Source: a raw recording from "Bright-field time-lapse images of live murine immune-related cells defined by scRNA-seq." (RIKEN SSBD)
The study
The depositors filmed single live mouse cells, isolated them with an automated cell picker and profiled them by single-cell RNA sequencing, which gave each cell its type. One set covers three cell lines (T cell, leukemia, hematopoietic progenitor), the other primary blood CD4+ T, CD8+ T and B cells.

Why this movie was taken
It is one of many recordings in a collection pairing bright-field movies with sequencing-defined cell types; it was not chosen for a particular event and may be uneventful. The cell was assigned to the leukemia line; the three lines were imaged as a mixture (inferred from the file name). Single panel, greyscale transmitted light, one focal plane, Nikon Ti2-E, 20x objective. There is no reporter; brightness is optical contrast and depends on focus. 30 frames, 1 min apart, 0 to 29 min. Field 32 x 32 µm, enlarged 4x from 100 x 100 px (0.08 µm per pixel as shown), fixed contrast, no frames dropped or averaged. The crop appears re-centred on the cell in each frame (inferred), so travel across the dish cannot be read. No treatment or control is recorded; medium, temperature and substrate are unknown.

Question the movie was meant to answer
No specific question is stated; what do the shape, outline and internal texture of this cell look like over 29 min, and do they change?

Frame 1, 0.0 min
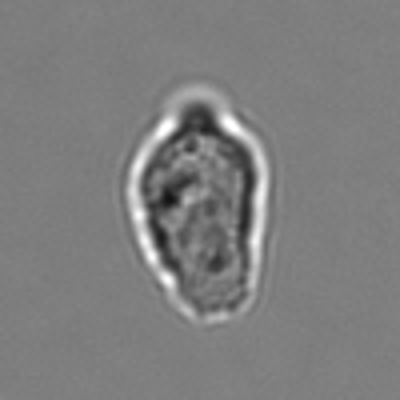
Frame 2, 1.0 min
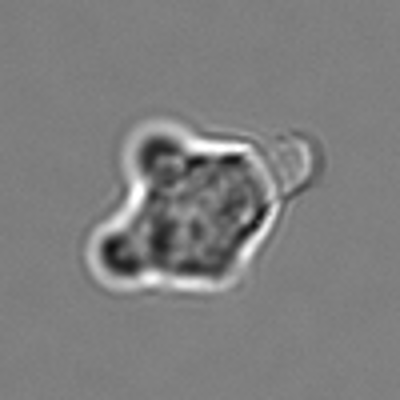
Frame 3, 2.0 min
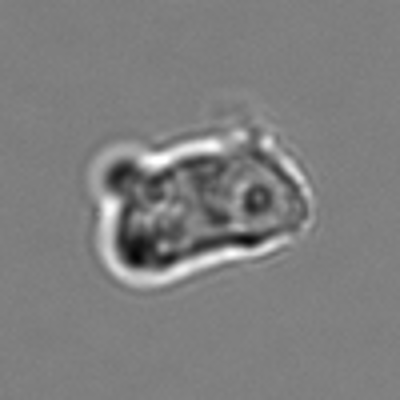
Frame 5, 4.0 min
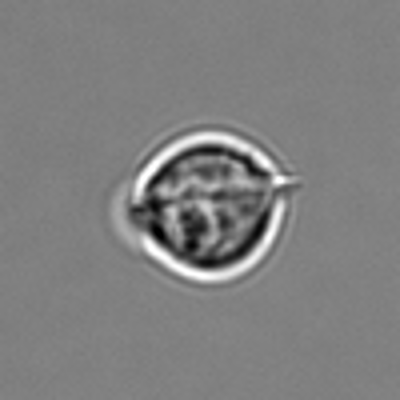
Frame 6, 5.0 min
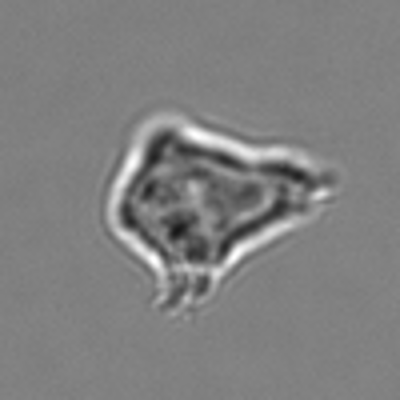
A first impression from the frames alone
The rear keeps its compass side through the stall and the turn, and the cell later returns to the heading that rear predicts. Seen: a dark-centred lobe or corner with a soft halo sits on roughly the same side of the cell in nearly every frame, although its form changes each minute. It stays there during the 5-11 min stall. At 23-24 min the cell extends along a new course and the lobe is left on a flank. It is missing at 25 min, and a soft margin or lobe is back on the original side at 26-29 min as the cell returns toward its old course. Earlier notes read this as a uropod lagging behind the turn. A further reading is that the rear stores the heading and the turn was a side excursion overruled by an unmoved rear. Known: in other leukocytes, rear myosin and membrane organisation can stabilise polarity for minutes. Inference: rear memory. Constant flow, a gradient, or an illumination tilt that softens one side's halo could give the same picture.

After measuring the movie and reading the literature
A crawling cell's rear lags through a detour
One crawling mouse leukemia cell kept its trailing knob on nearly the same side through a pause and a four-minute sideways detour and then moved near its old course again, but this is a single event, and across four such cells the rear did not forecast later direction measurably better than a few minutes of recent path did.

First, what speaks against the claim. Rear memory requires that rear position forecast travel better than path history, repeatedly. Across four leukemia cells it beats the last minute's heading (by 0.13, interval 0.02-0.24) but not significantly a 2-, 4- or 8-minute path average. Of seven sustained turns under one preset rule, one reverted to the old course, in a cell whose rear could not then be marked. Blind marking, a rear marker, perturbation, and neighbours or inert particles could not be had.

What is seen in this cell: it crawls like a polarised leukocyte, with a changing front at lower right and a dark haloed knob at upper left. Camera-fixed background texture restores its travel (imposed shifts recovered 60 of 60). It went 35 µm down and right, stalled from 5 to 11 min, moved 55 µm on nearly the same course, veered about 69° for four minutes (23 µm), then went 14 µm near the old course. The knob stayed near 125° from 5 to 24 min, about 67° off the position opposite the detour. It was less fixed early (91-187°) and absent at 25 min, so it may have re-formed. The return is one event and depends on the window: at 25-29 min it fits the rear, at 24-28 min the heading is nearer the detour.

In the three sister cells the rear's compass side changes widely; one knob swung 80° in a minute at a bend, another's rear moved from top to left and stayed. The rear is on average within 4-13° of opposite the net path in all four cells, as a trailing end must be.

Some measurements lean the other way. In the main cell rear-heading correlation is highest at +6 minutes (0.48, scan edge) rather than its -2 minute peak (0.39). When rear and path average disagree strongly, the rear is nearer later travel in 10-11 of 15-16 frames. In one sister cell the rear had already swung before two of four turns. None is decisive.

The knob is a shape, not an illumination shadow, though halo softness is partly optical. An outside bias is open: all four leukemia cells end rightward and downward (p=0.017, post hoc); including the progenitor cell p is 0.15.

The record reports none of this and no paper was found. Nearest opened work is PMC8595366, where neutrophil-like cells revert after transient redirection; minute-scale axis memory is known in Dictyostelium (PMC7877599). The likeliest reading is a trailing rear during a short detour in a persistent walk; the cause of the return is untested.

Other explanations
1. Rear stores heading and overrules the detour (about 10%). FOR: main, 1 event, and the mild lobe advantages listed above. AGAINST: the return is window-dependent and 1 of 7 sustained turns reverts; no significant gain over 2-8 min path memory. The needed tests (many turns, blinded rear marker, rear perturbation) cannot be run here.
2. Outside bias (gradient, flow, tilt) holding rear and heading (about 30%, may coexist with the best explanation). FOR: net headings of 4/4 leukemia cells -55, -62, -15, -12° (R 0.92, p=0.017; plate-8 pair 7° apart). AGAINST: post hoc, n=4; HPC cell goes to -169°, p=0.15 with it; step correlations between movies about 0; p8_11 stops for its last 7 min. Whether movies share time or field is unknown; no neighbour or inert particle is in view.
3. Stage or crop drift (<5%): camera-fixed texture cannot see stage motion in main itself; T cell 1 µm net and no common steps argue against it, but on other plates.
4. Illumination tilt (<10% for the knob): the knob is a shape and points many ways in other cells, yet a fixed soft side does exist (T cell R 0.85).
5. Chance in a persistent random walk: not excluded with one turn.

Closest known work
Nearest: PMC8595366 (opened): HL60 neutrophil-like cells in channels; a strong myosin-II rear is refractory to new input, and 'strong responders' transiently flip direction then revert to the original polarity, in gradient or uniform serum. Same: transient redirection then return. Differs: optogenetic, 1D, molecular readout. Left as new here: at most one spontaneous, uncued, 2D example in a mouse leukemia line.
PMC7877599 (opened): Dictyostelium long-term memory of polarity axis via rear myosin (forgetting half-time 88 s; axis change half-time 100-130 s); similar memory reported in neutrophils. Same: minute-scale axis lag. Differs: organism, pseudopod resolution.
PMC9763939 (opened): uropods and migration persistence in leukemic B lines; passages read give no rear-azimuth prediction.
Abstract only: PMC2808253 (microtubules and uropod stability in T cells); PMC10150694 (competing neutrophil fronts commit late); PMC13015316 (myosin II and persistence in neutrophils).

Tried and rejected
Two automated soft-side indices: rejected, they disagreed with visible lobes and were biased in the static T cell. A check segmentation filled the frame; centroids redone in a check. p8_11's first step is low-confidence (c=0.25). In p9_68 crop position was used because the cell leaves the frame, and that position lies near the knob. Main could not be placed on the sensor relative to other movies. The 17-event test is outlier-selected; its path-average counterpart gave 10 of 20. Added marking error of 15° or 30° moves lobe minus 4-min path to 0.00 or -0.06, so the null result is not rescued by it, but marking error could also hide a small lobe advantage.
Projection/excerpting: single plane, no averaging or dropped frames. The re-centred 32 µm crop hides travel (restored here) and removes neighbours; one-minute sampling can miss a rear that dissolved and re-formed, as the 25-min frame suggests; focus changes the halo.

